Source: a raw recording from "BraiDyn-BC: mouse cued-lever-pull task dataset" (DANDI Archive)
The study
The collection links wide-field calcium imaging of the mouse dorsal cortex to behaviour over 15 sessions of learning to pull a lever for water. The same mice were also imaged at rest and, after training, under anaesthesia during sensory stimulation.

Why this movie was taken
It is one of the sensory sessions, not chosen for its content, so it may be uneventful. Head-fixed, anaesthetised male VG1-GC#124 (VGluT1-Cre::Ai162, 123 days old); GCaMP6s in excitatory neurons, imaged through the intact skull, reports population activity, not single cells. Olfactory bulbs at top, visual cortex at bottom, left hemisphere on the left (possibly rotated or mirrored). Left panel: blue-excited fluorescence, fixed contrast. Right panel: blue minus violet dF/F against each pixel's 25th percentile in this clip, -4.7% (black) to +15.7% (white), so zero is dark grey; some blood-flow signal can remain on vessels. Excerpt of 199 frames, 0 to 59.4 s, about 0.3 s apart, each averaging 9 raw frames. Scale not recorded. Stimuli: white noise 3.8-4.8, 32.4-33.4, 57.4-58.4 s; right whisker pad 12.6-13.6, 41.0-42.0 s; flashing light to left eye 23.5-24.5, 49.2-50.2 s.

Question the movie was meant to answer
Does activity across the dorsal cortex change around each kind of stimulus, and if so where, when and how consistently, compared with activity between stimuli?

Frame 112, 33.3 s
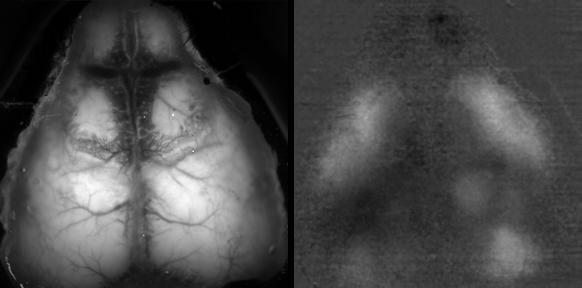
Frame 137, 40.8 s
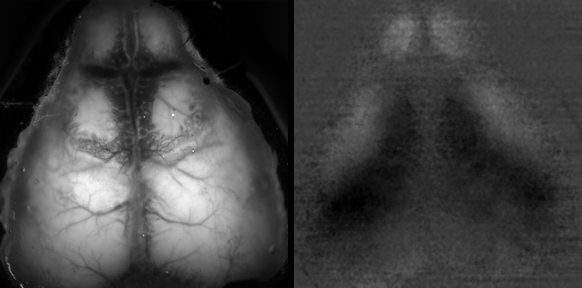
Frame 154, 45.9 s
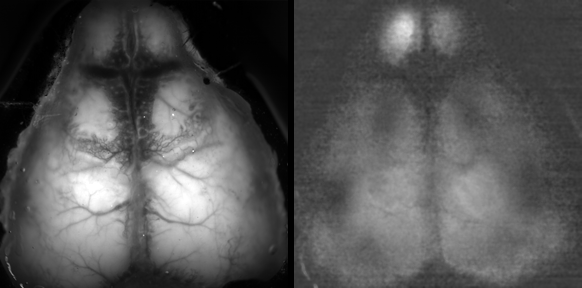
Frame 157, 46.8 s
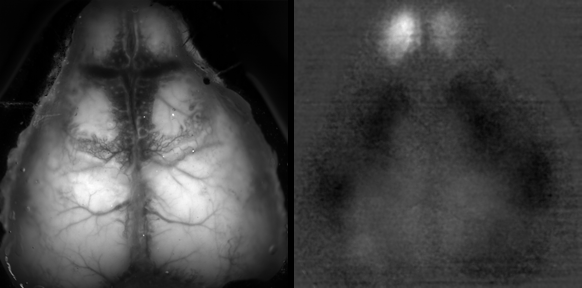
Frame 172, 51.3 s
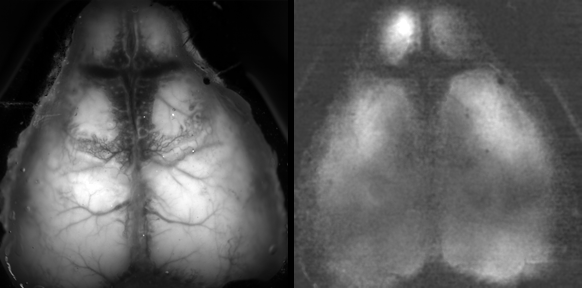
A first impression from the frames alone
Anterolateral cortex and the medial-posterior cortex behave as two bilateral modules that can hold opposite states. Seen: the anterolateral bands are strongly active over quiet medial and posterior cortex at 33.3-35.7, 40.5 and 50.7 s. The reverse, with bands at or below baseline beside active medial or posterior cortex, appears at 21.6, 37.2, 47.4 and 57.6 s. The notes describe single episodes; the contact sheets show both polarities recurring in mirror-image pairs. The near 33.3-35.7 s episode also outlasts most other active phases. At other times (18.6, 31.8 s) both modules are active together, so the opposition is not obligatory. Known: anaesthetised slow waves are often widespread and travelling, and local Up/Down states also occur. Inference: separate thalamic loops, or competition between networks, could let one module stay Up while the other is Down, with callosal or shared thalamic drive pairing the sides.

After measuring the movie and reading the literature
Front-side cortex runs partly on its own
In one minute from one anaesthetised mouse, matching strips of front-side cortex in both hemispheres rose and fell together but with little relation to the rest of the cortex, so the two were sometimes in opposite states, though no more often than chance predicts.

The test that matters most went against the stronger reading. If front-side cortex competed with the rest, opposite states should exceed chance; they did not, in 0 of 15 threshold and region tests. The near-independence was found in 1 of 6 movies.

What is seen is nevertheless real. Mirror-image bands of anterolateral frontal and somatosensory cortex were active over a quiet medial-parietal cortex in 24 of 199 frames, and the reverse held in 14. Good examples are 33.3, 40.5 and 50.7 s, and 21.6, 37.2 and 57.6 s. The reader's 47.4 s example is weak. Left and right bands correlate at 0.99, but at only 0.14 and 0.09 with medial frontal and parietal cortex, which correlate at 0.87 with each other. Clustering by time course alone draws the same border, and blue-only fluorescence shows the same traces.

The better description is partial decoupling by speed. Faster fluctuations are shared at zero lag (r=0.50), whereas those below 0.12 Hz are not (r=-0.13), whichever of six cut-offs is used. Coupling fell from 0.54 in the first half to 0.05 in the second, p=0.014 after the fact. The bands' long active phases, up to 6.6 s, are no longer than their own spectrum predicts (p=0.64).

Some results lean towards opposition: a delayed trough (r=-0.39, MP leading by 1.5 s, p=0.009 uncorrected) and a slow correlation of -0.38 after off-brain regression, which resembles global-signal removal. Weak antagonism is therefore not excluded. Bands also rose after all three noises and both lights, although the long phases began before nearby stimuli.

Elsewhere, a similar parcel appears in all three other anaesthetised movies at three clusters and in neither awake movie. A clear bands-only episode occurred in the same mouse next day, yet the overall correlation there was 0.68 and in the others 0.69-0.93, with opposition below chance in five of five. ROIs were not atlas-matched across mice.

Cause is untested. Drifting anaesthetic depth or local excitability would fit; thalamic loops cannot be judged from this imaging. Baseline choice and subtraction do not explain it, but excerpting one minute may have caught a rare stretch.

The passages read of the source paper describe trial-averaged sensory maps. The nearest paper opened already reports a bilateral anterolateral calcium network; anaesthesia-specific anti-correlation and state-dependent compartments are also known. What remains is a slow-band decoupling seen once, a new case of a known kind.

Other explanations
1. Competition or mutual inhibition (about 12%). For: MP leads an AL trough by 1.5 s, r=-0.39, p=0.009 uncorrected, one of several tests; slow-band r becomes -0.38 after regressing an off-brain patch, although that patch carries scattered cortical light and so acts like global-signal removal, which itself favours negative values; the slow-band bootstrap interval is -0.48 to 0.01. Against: 0 of 15 opposition tests above chance.

2. Haemodynamic or correction artefact (about 3%). Against: blue-only traces nearly identical. Violet was inferred from the display, not measured, so the independent correction the reader asked for is not done.

3. Travelling wave delay as main cause (about 7%). For: delays occur in single phases, and the -1.5 s trough. Against: best positive AL-MP correlation is 0.14, at lag 0.

4. Stimulus drive (about 3%). Against: long AL phases start at 30.0 and 48.0 s, before the 32.4 s noise and 49.2 s light; changes after the 2 whisker stimuli were +1.0 and -3.6. But AL rose after 3 of 3 noises (3.1, 1.7, 1.0) and 2 of 2 lights (3.4, 2.7), so modulation is not excluded.

5. Shared olfactory bulb signal: slow AL against bulb r=-0.01.

Thalamic loops and callosal pairing are untested.

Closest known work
Nearest opened: PMC10764905 (passages). Wide-field GCaMP6f with fMRI in lightly isoflurane-anesthetised mice finds bilateral overlapping networks, one (OC-5) largely the anterior lateral motor area, extended to supplementary somatosensory cortex for fast calcium. Same: a bilateral anterolateral calcium network. Differs: average communities; no opposed states in the passages read; awake organisation was similar.

PMC5648115 (opened, passages): GCaMP6 under ketamine/xylazine shows anterior-posterior anti-correlation at 0.4-4 Hz, partly attributed to propagating delta waves, absent awake. Same: anaesthesia-specific opposition. Differs: there fast activity is opposed; here fast activity is shared and slow activity is not, with an anterolateral border.

PMC7329332 (opened, passages): rat fMRI, compartmentalised under medetomidine, cortex-wide under isoflurane slow waves. Fits state-dependent coupling.

PMC9722264 (opened, passages): persistent versus slow-wave states in mouse wide-field calcium; no anterolateral domain in passages read.

PMC5401891 (opened, passages): wave motifs under barbiturate, only events covering at least 50% of cortex; very lateral and frontal regions outside its window.

PMC3928052 (Mohajerani 2013; not in the open collection, a check, title only): alternating motifs defined by regional axonal projections; probably the nearest concept, unread. Vanni and Murphy on cycling between macroscale modules is recalled only and not found.

Left as new: slow-band decoupling with shared fast activity across this border, in 1 movie.

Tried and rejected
Antagonism above chance: 0 of 15 tests, with power for moderate coupling only. Unusually long AL phases: rejected, p=0.64. Haemodynamics: blue-only traces agree. Positive fixed delay: none. Bulb coupling: none. Stimulus locking: not consistent for whisker, few trials. ROI choice: clustering and ROI grid agree. Processing: the 25th-percentile baseline shifts every trace by a constant and cannot alter correlations (established); 0.3 s averaging leaves activity below 1.6 Hz but would hide faster propagation; clipping in ROIs is under 1%; subtraction is excluded by blue-only traces. Excerpting could have produced it: a 60 s window from 15 min may have caught a rare stretch, and this cannot be tested here.

